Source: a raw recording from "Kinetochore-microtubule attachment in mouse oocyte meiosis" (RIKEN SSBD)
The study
The authors use mouse oocytes to ask how the stability of kinetochore-microtubule attachments is regulated in space and time during meiosis I, looking at the kinases Aurora B/C and Cdk1 and the phosphatase PP2A.

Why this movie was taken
It is one of a set of recordings of oocytes expressing different PP2A regulatory subunits (PR72, B55 or B56), apparently made to compare where they localize. Here the subunit is PR72 ("B2alpha" in the file name, probably B''alpha) fused to three mEGFPs. No drug or other treatment is stated. Left panel: fluorescence, with the fusion in green and H2B-mCherry (chromosomes) in magenta, a maximum projection of 17 confocal planes 1.5 µm apart, so depth is lost. Right panel: transmitted light, middle plane only. The field is 30 µm (0.068 µm per pixel in the raw data). There are 60 frames about 15 min apart, 0 to 887 min; the stage at time 0 is not recorded. One frame is missing and black. Whole-field jumps are probably microscope re-centring. Images are smoothed, gamma 0.8, with one fixed contrast per channel, so a weak channel may show mostly background; bleaching is uncorrected. No kinetochore or microtubule marker is listed.

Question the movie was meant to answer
Where is the PR72 fusion relative to the chromosomes over the recording, and does its distribution change?

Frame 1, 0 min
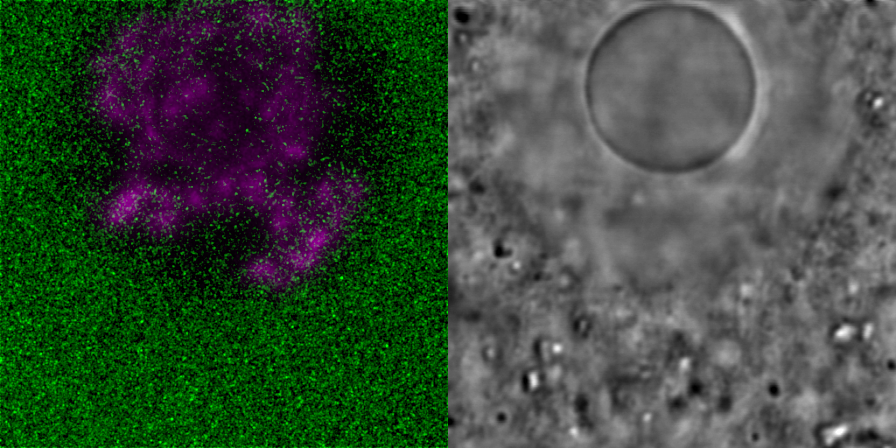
This mouse oocyte is still in prophase I arrest, with its germinal vesicle intact. In transmitted light, the smooth nucleoplasm holds a spherical nucleolus about 11 µm across, and granular cytoplasm surrounds the nucleus. H2B-mCherry marks chromatin partly gathered around the nucleolus, with brighter clumps and strands reaching out into the nucleoplasm, so individual bivalents are not yet resolved.

When such oocytes resume meiosis, rising Cdk1 activity normally breaks down the nuclear envelope and condenses the bivalents. A spindle then assembles without centrioles, and kinetochores gradually acquire stable microtubule attachments before homologues separate and a polar body is extruded. Aurora B/C phosphorylation destabilises attachments, and PP2A can oppose it. PP2A's regulatory subunits help determine where the phosphatase acts; B56, for example, is known to be recruited to kinetochores and centromeres. The recording asks whether PR72 also goes to chromosomes once the envelope no longer separates them from the cytoplasm.

For now, the PR72 fusion is mostly cytoplasmic and largely excluded from the nucleus, which shows as a dark area even in the projection. The signal is weak and grainy, and the specks over chromatin look like noise, so they are not evidence of binding. This exclusion probably reflects poor nuclear import, or active export, of the tagged protein.

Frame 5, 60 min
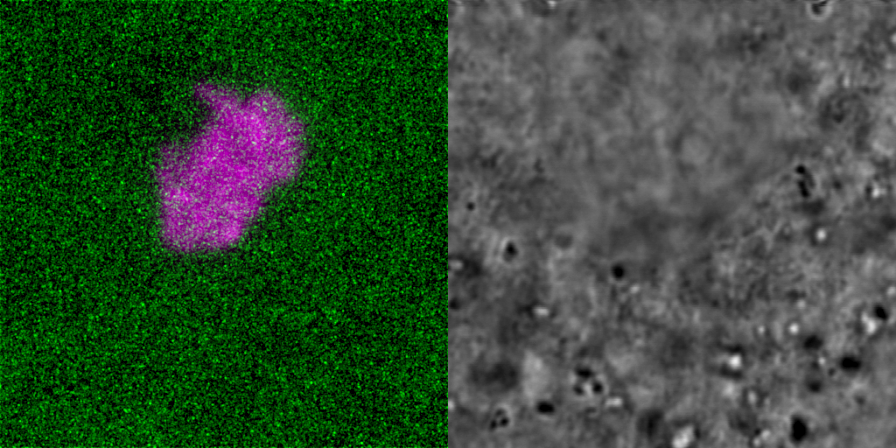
The oocyte has resumed meiosis: between 45 and 60 min its nuclear envelope broke down. Until 45 min the chromatin clumps shifted inside an intact nucleus with a persistent nucleolus. One frame later the nucleolus and nuclear boundary are gone, leaving a smooth region that organelles have not yet filled. Such abrupt disassembly fits a switch-like rise in Cdk1 activity, which phosphorylates lamins, pore proteins and nucleolar components. The oocyte was therefore probably already released from arrest when recording began.

The chromosomes have condensed and gathered into one mass about 10 µm across, with much brighter H2B-mCherry, though individual bivalents cannot be resolved. Early microtubules probably help gather them, but are not labelled here.

The PR72 fusion now spreads through most of the former nuclear space, so the barrier was what excluded it. Grainy signal overlaps the chromosomes without distinct foci, and the projection includes cytoplasm above and below them, so this shows access rather than recruitment.

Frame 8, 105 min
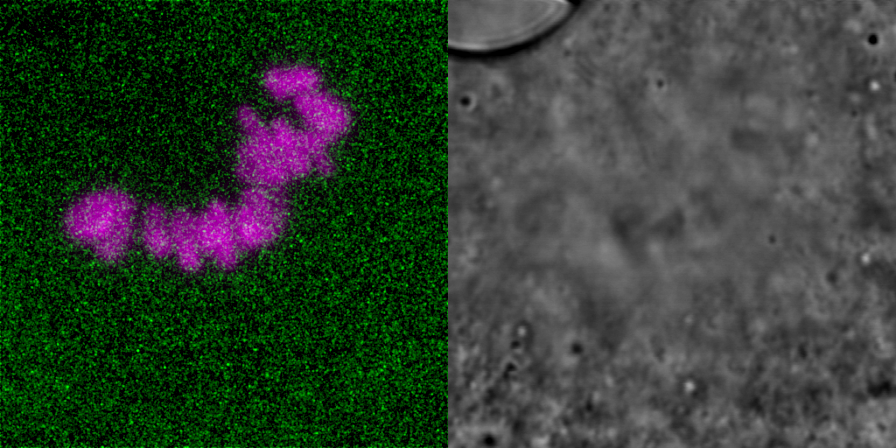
The oocyte is in early prometaphase, and its chromosomes are individualising and spreading. At 75 min they still form one compact, elongated mass; by 90 min it is lobed and extending, and by 105 min it is an open curved chain spanning roughly 20 µm, with bivalent-sized lobes and one clump at the end almost detached. In other mouse oocytes, microtubules at this stage form a ball, and forces along chromosome arms, with mostly lateral kinetochore contacts, push bivalents to its surface into a belt before stable end-on attachment. This arc is probably such an arrangement, but microtubules are unlabelled and projection hides whether it closes in depth.

The PR72 fusion still forms no lasting foci on chromosomes: the specks change from frame to frame. Its signal is weaker inside the arc's concavity and beyond it, perhaps because an assembling spindle excludes it, or because of the smooth refractile body or cell boundary now entering the field. This dim zone therefore says little about targeting.

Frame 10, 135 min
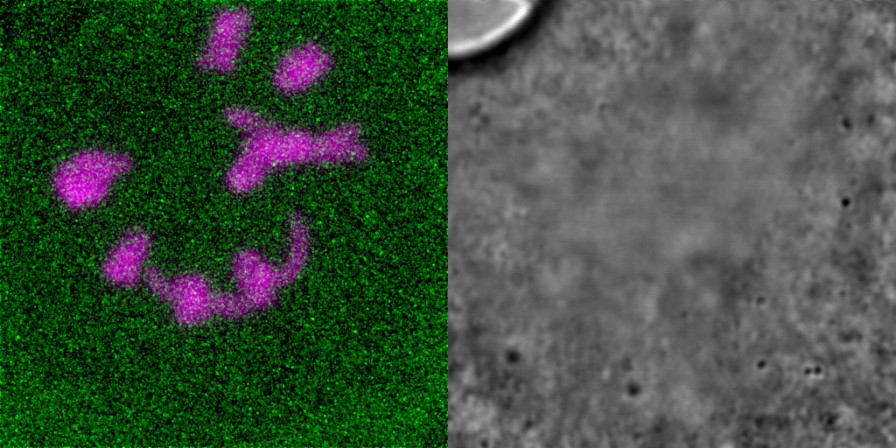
The oocyte's chromosomes are dispersing further, and the continuous chain seen at 105 min has broken into separate groups. Most of this happens by 120 min. By 135 min the gaps have widened, and the chromosomes spread about 21 µm in both directions around a chromosome-free centre. A mouse oocyte has 20 bivalents, so most of the compact bodies probably still hold several, although chromosomes reach the edge of the field and some may lie out of view. The thin, curved strands and the branched cluster are probably bivalents or their arms under tension, pulled or pushed apart by microtubules and motors. An expanding microtubule ball would explain the outward movement, but the outlying groups make this looser than a tidy prometaphase belt, and nothing here shows stable end-on attachment.

The PR72 fusion remains diffuse, without persistent foci on the now better-separated chromosomes. Its signal now reaches the chromosome-free centre more evenly, which weakens the earlier suggestion of spindle exclusion. Because the field also shifted, the extra signal need not mean redistribution.

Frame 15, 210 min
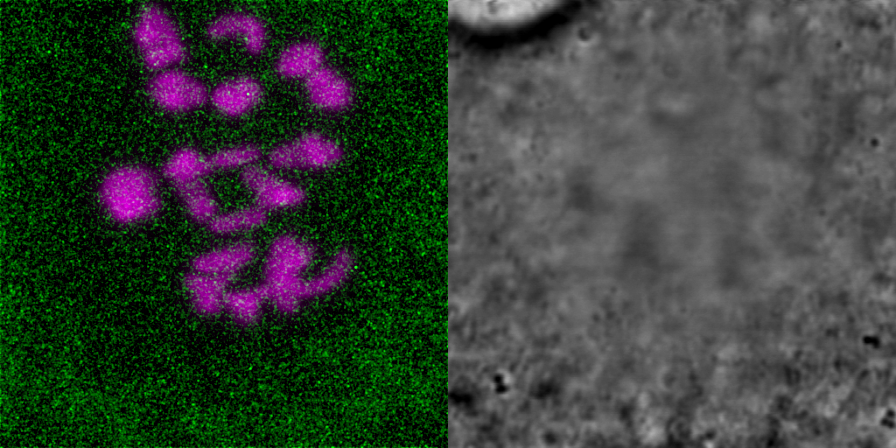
The oocyte's bivalents are individualising and keep rearranging in prometaphase, with no metaphase plate yet. The biggest separation comes between 150 and 165 min, when the branched cluster and lower chain resolve into rods, hooks and V shapes, the forms expected of homologues joined by chiasmata. The long curved strand persists to 195 min, so it is probably a stretched bivalent or linked pair. By 210 min chromosomes have moved into the formerly empty centre, where several overlap as a ring in projection. Microtubule motors probably drive these moves while attachments remain changeable, but rotation of the whole assembly could also contribute.

The PR72 fusion still forms no lasting chromosomal foci. Its overall signal rises and falls from frame to frame, low at 150 min, higher at 180 and low again at 210, so changes of imaging depth explain it better than steady bleaching or loss of protein. Within each frame, though, PR72 is becoming dimmer around the chromosomes than in the outer cytoplasm. This dim zone roughly matches the smooth, organelle-poor region in transmitted light, reviving the idea that a growing spindle partly excludes PR72 or the organelles around it. Depth-dependent signal loss remains possible.

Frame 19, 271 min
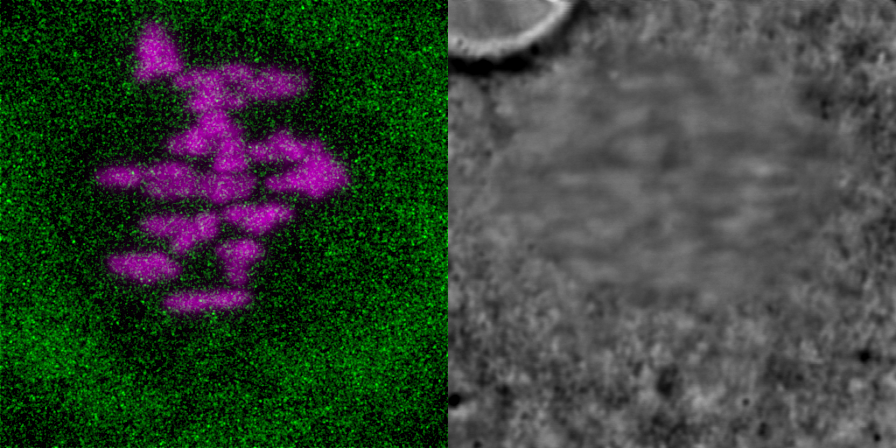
The oocyte's spindle has probably become bipolar, and its bivalents are lining up with the spindle axis. At 226 min many rods are still oblique; by 241 min most lie nearly parallel, and the alignment persists to 271 min. Over the same period, fine striations running the same way emerge in the smooth, organelle-poor region, clearest from 256 min. They are probably microtubule bundles, as motors sort the earlier array into two poles about 3 h after envelope breakdown. Elongation along this axis suggests homologous kinetochores are being pulled toward opposite poles, although end-on attachment cannot be confirmed. Congression is incomplete: by 271 min more bivalents overlap near the middle, but the set still spans about 17 µm along the axis, so there is no tight plate.

PR72 still forms no persistent foci on the stretched bivalents. Its dim zone roughly matches the striated region, strengthening the case for spindle-associated exclusion, though depth-dependent loss could contribute.

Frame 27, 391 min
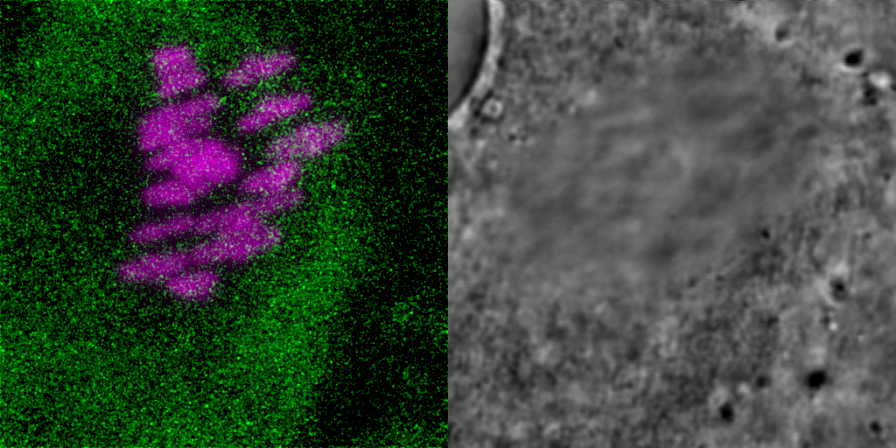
The oocyte's bivalents stay aligned along a bipolar spindle but still form no tight plate. From 346 min the PR72 signal falls off beyond one spindle end, and by 376 min a fairly sharp edge has appeared about 10–11 µm from the centre of the chromosomes, probably the oocyte boundary. The spindle could be moving toward the cortex, which actin drives in other mouse oocytes. However, transmitted light shows only blurred texture there and no crisp membrane, so the imaged planes may instead have shifted toward the oocyte's upper or lower surface. The refractile body, probably an injection oil droplet, has moved farther from the spindle.

The bivalents tilt together with the striations to roughly 20°, so the whole spindle probably turns. They still span about 17 µm along its axis, so tension and microtubule pulling persist without full congression. A gap opens in one half of the set only between 376 and 391 min. Homologues could be starting to separate there, but unequal rearrangement is as likely, because elsewhere chromosomes still bridge the middle.

PR72 forms no persistent foci. Specks are denser over chromosomes near the brighter cytoplasm, probably projected overlap, and the spindle zone stays dim.

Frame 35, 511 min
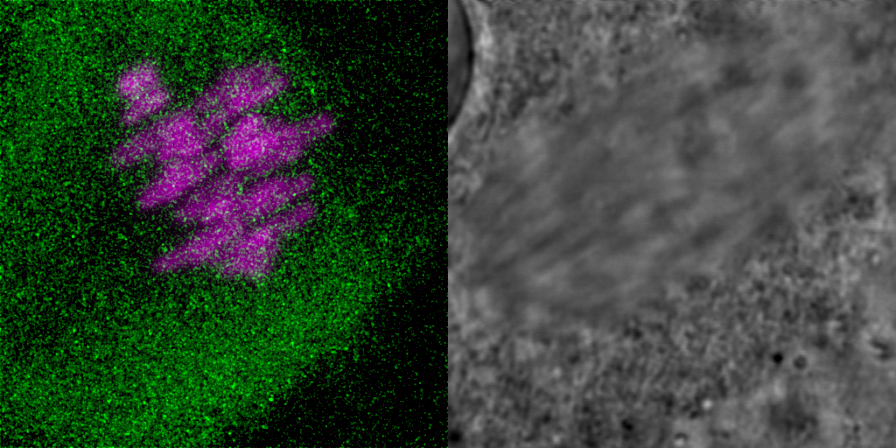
The oocyte remains in late prometaphase or an untidy metaphase I, with bivalents still under tension and no anaphase. The gap noted at 391 min persists at 406 min but is bridged by 436 min, so it was rearrangement rather than homologue separation. The bivalents keep shifting along the axis, drawing somewhat closer at times but not settling into a tight plate, and one compact body remains apart. It is now about 7.5 h after envelope breakdown, by when three other oocytes with the same construct had separated their homologues, so this one is becoming late. Attachments are probably still being adjusted, and checkpoint signalling may be delaying anaphase.

The spindle has probably lengthened and turned further: its striated, organelle-poor region becomes longer and narrower, especially by 496–511 min, and tilts together with the bivalents to about 30–35°. One end reaches into a region of little PR72 signal where transmitted light still shows striations, so that dimness is at least partly the spindle itself. The oocyte boundary beside it is now about 14 µm from the centre of the chromosomes, farther than at 391 min, so approach to the cortex is not supported.

PR72 stays mainly cytoplasmic and depleted from the spindle. Specks over the chromosomes seem denser late on, but the nearby cytoplasm brightens too and remains brighter; there are no persistent kinetochore-like pairs, and noise or projected cytoplasm could explain the specks.

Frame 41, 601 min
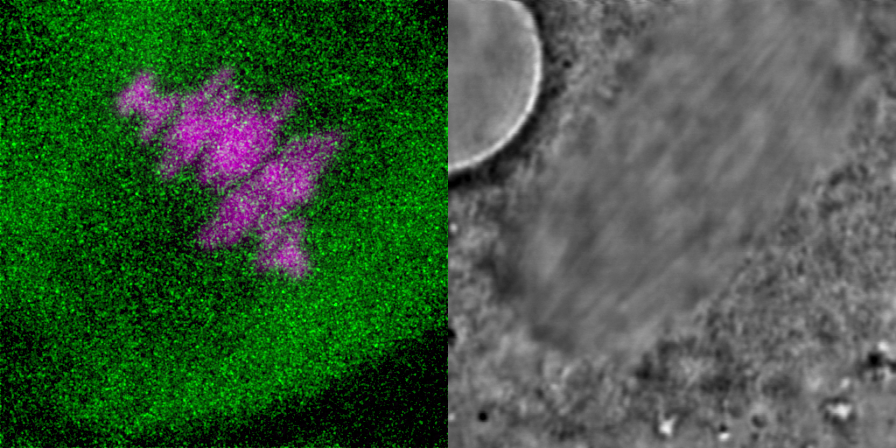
The oocyte's bivalents have drawn into a narrower band across the spindle equator, its closest approach to a metaphase I plate so far. At 511 min stretched bivalents still reached about 14–15 µm along the axis. By 601 min most lie within about 8–10 µm, with one group still reaching about 12 µm, and the once isolated body now adjoins the band in projection. More balanced pulling on paired kinetochores probably centres them. About 9 h after envelope breakdown there is still no anaphase; gaps at the band's end open and close between frames.

The spindle turned steadily, its striations and bivalents tilting together from about 30° to 50°, and its organelle-poor zone is now a well-bounded barrel. PR72-containing cytoplasm now flanks the spindle where the signal had been dim. The visible oocyte edge lies beside the spindle rather than beyond its end, about 16 µm from the centre of the chromosomes, so the spindle is not drawing closer to it.

PR72 remains cytoplasmic and depleted on both sides of the band, without persistent chromosomal foci.

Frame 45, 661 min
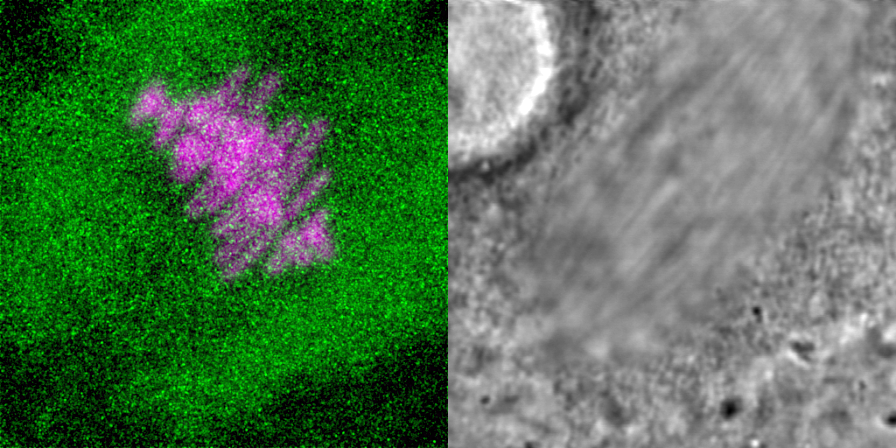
The oocyte is holding its bivalents in a metaphase I-like band, still without anaphase about 10 h after envelope breakdown. The band stays roughly 8–11 µm deep along the spindle axis, and rods oriented along that axis remain visible at its edges, so homologues are probably still joined and under tension. One long bivalent reaches toward a pole at 616 min and is drawn back over the next two frames. The group at one end of the band parts at 631 min and adjoins it again by 646 min. Such reversals suggest opposing pulls still being adjusted, rather than homologues separating. The spindle's striations persist at about 50°, so its earlier turning has largely stopped.

PR72 remains mainly cytoplasmic. Its signal over the chromosomes strengthens by 661 min, but so do the surrounding cytoplasm and H2B-mCherry, while the droplet's blurred rim indicates a focal shift. Over the chromosomes PR72 stays just below its immediate surroundings, and it does not follow H2B-mCherry brightness from place to place. This is therefore not convincing recruitment and makes bleed-through unlikely, although weak association cannot be excluded.

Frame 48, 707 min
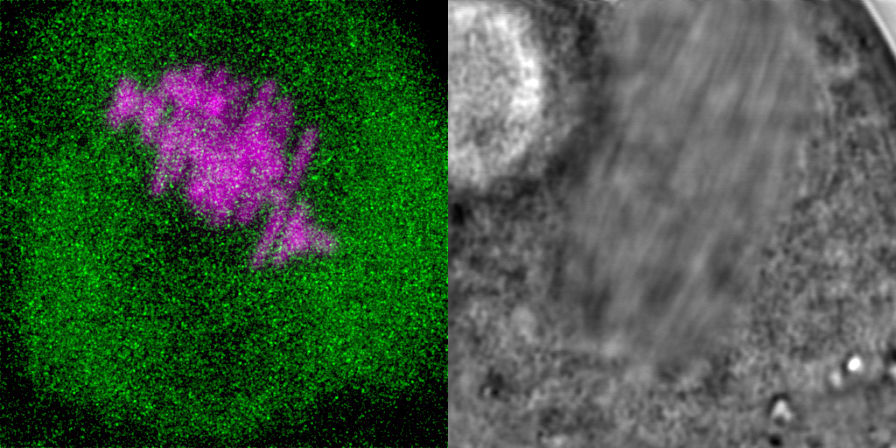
The oocyte remains in metaphase I-like arrest or delay about 11 h after envelope breakdown, and its spindle is turning again. The striations turn gradually from about 50° to 65°, and the bivalent rods follow, mostly between 692 and 707 min, reaching about 70°. The droplet shifts slightly round the chromosomes in the same direction. Cortical actin or uneven cytoplasmic forces could drive this. The oocyte's edge now enters beside the spindle, about 15 µm from the centre of the chromosomes.

The bivalents merge into a more continuous mass in projection, yet still span about 9–12 µm along the axis, with rods at the margins. This probably reflects overlap as the spindle rotates rather than tighter congression. The end group stays just attached, and no two homologue sets part.

PR72 remains depleted on the poleward side of the chromosomes, matching the organelle-poor barrel. Its signal over chromosomes weakens as the nearby cytoplasm dims, favouring projected overlap over recruitment at 661 min.

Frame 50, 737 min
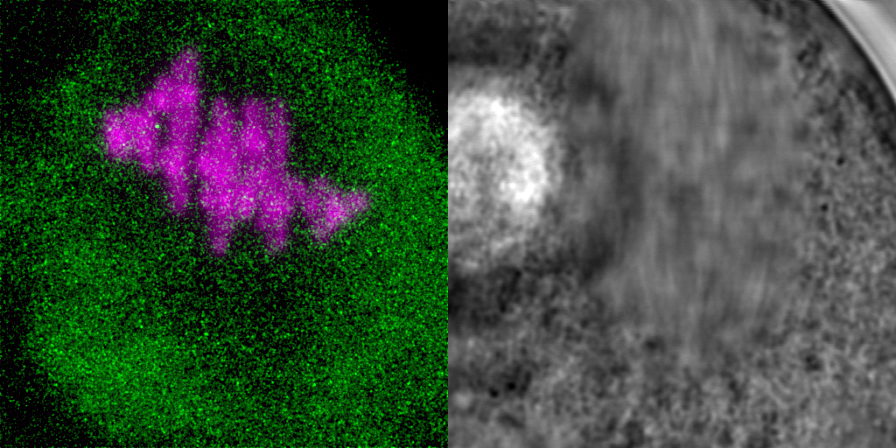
The oocyte is still in a metaphase I-like state about 11.5 h after envelope breakdown, and its spindle keeps turning. Striations and bivalents swing together from about 65–70° to nearly 90°, so the attachments probably hold as the whole structure rotates. The droplet swings round the chromosomes the same way by a similar angle, nearly 20°, so a larger part of the oocyte's contents is probably turning with the spindle. The continuous mass at 707 min resolves into parallel rods from 722 min, supporting the view that projected overlap, not tighter congression, had merged them.

By 737 min several rods or end-to-end overlapping bivalents span about 10–11 µm along the axis, and one near the end of the band reaches farther toward a pole. The new gap beside that group runs parallel to the axis, so it separates neighbouring bivalents rather than homologues. The chromosomes are therefore probably still under bipolar tension, with alignment imperfect and no sign of anaphase.

PR72 remains cytoplasmic and dim in the organelle-poor spindle region. Its signal over chromosomes stays sparse despite their clearer separation; an isolated bright speck at 737 min is probably noise, not kinetochore recruitment.

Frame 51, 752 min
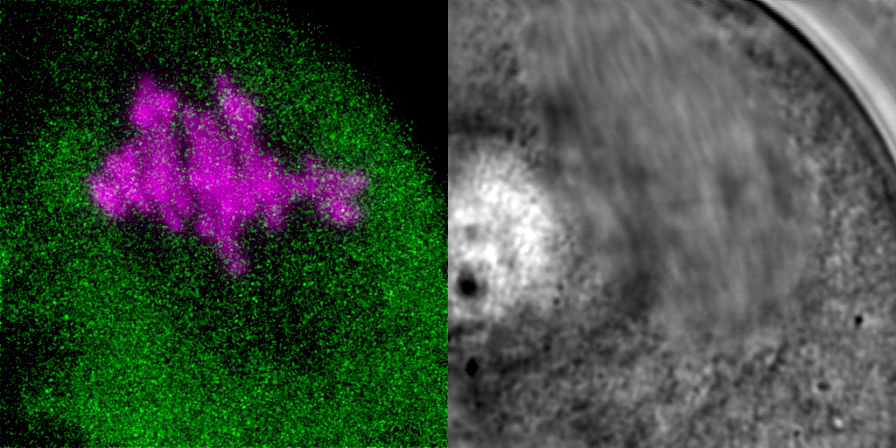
The oocyte remains in a metaphase I-like state about 11.7 h after envelope breakdown, with its spindle still turning and its bivalents realigning unequally. Striations and chromosome rods swing together past 90° to roughly 110°. Most chromosomes lie near the equator, but two knob-ended projections reach toward one pole and a thinner one toward the other, so the full set spans about 14–15 µm along the axis. These are probably stretched or poorly aligned bivalents under unbalanced pull. They could precede homologue separation, but the mass is continuous across the equator, so anaphase is not shown.

The droplet swings round the chromosomes by about the same angle as the spindle and stays about 11 µm from them, so spindle and surrounding cytoplasm are probably turning as one body. The outermost chromosomes meanwhile come closer to the oocyte edge, from about 7 to under 5 µm. Rotation carrying the end of the chromosome band outward explains part of this, and a small movement of the spindle toward the cortex could explain the rest.

PR72 remains cytoplasmic and dim in the poleward spindle region. Denser specks over the outer chromosomes on the side facing bright cytoplasm fit projected overlap, without kinetochore-like foci.

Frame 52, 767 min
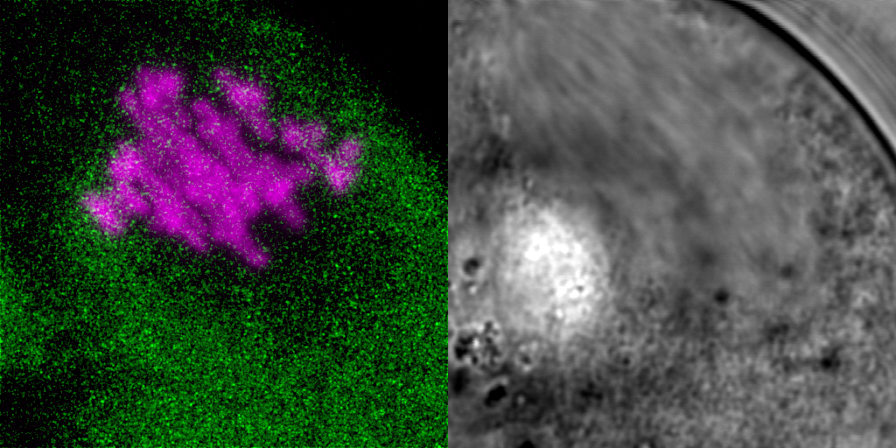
The oocyte remains in a metaphase I-like state about 12 h after envelope breakdown. Its spindle has swung again, with bivalents and striations tilting together from roughly 110° to 130°. The chromosomes now resolve into parallel oblique rods, several of them long, and the set still spans about 13–15 µm along the axis, so bipolar tension persists without a tight plate. The uneven projections at 752 min have become part of this array. The clearest gaps run along the rods, separating neighbouring bivalents rather than two homologue sets, so anaphase has not begun.

The droplet swings around the chromosomes in the same direction by a similar amount, as it did over the previous frames, so the oocyte or its cytoplasm is probably rotating with the spindle. The outermost chromosomes are now under 4 µm from the oocyte edge, but the chromosomes' centre has moved less than 1 µm toward it since 752 min, so any movement toward the cortex is slow beside the rotation.

PR72 remains cytoplasmic, forms no persistent chromosomal foci, and is still depleted beside the chromosomes in the spindle region.

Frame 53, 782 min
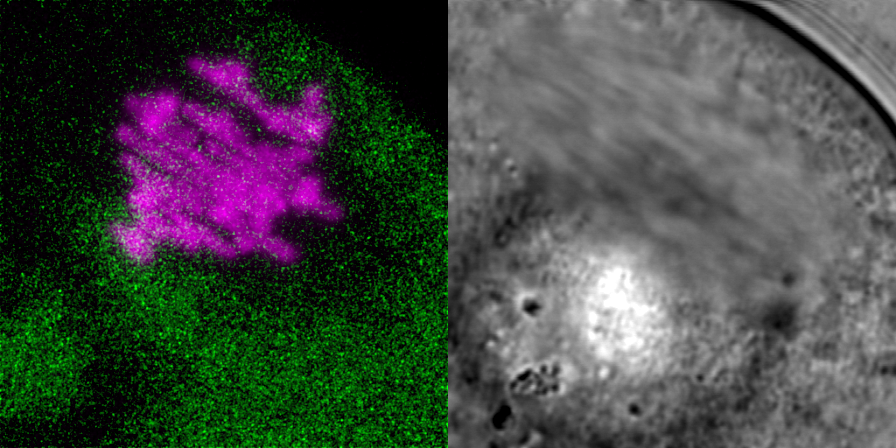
The oocyte remains in a metaphase I-like state about 12 h after envelope breakdown, still rotating with its spindle intact. Striations and bivalent rods swing together from about 130° to 145–150°, and the droplet and vacuole cluster move round in the same direction. This strengthens the case for rotation of the oocyte or its bulk cytoplasm, rather than the spindle turning within it.

The chromosomes still span about 15 µm along the axis. The outer group beside the cortex now lines up as one long oblique row, probably end-to-end or overlapping bivalents. A gap parallel to the axis separates it from its neighbours, while chromosomes remain continuous across the equator, so homologues have not visibly separated. The spindle lies more nearly along the nearby oocyte edge than pointing at it, with almost unchanged spacing, so nothing here suggests pole-first migration toward that edge.

PR72 stays cytoplasmic and spindle-depleted. Specks concentrate over chromosomes bordering bright cytoplasm at both sides, fitting projected overlap; no kinetochore-like pairs appear.

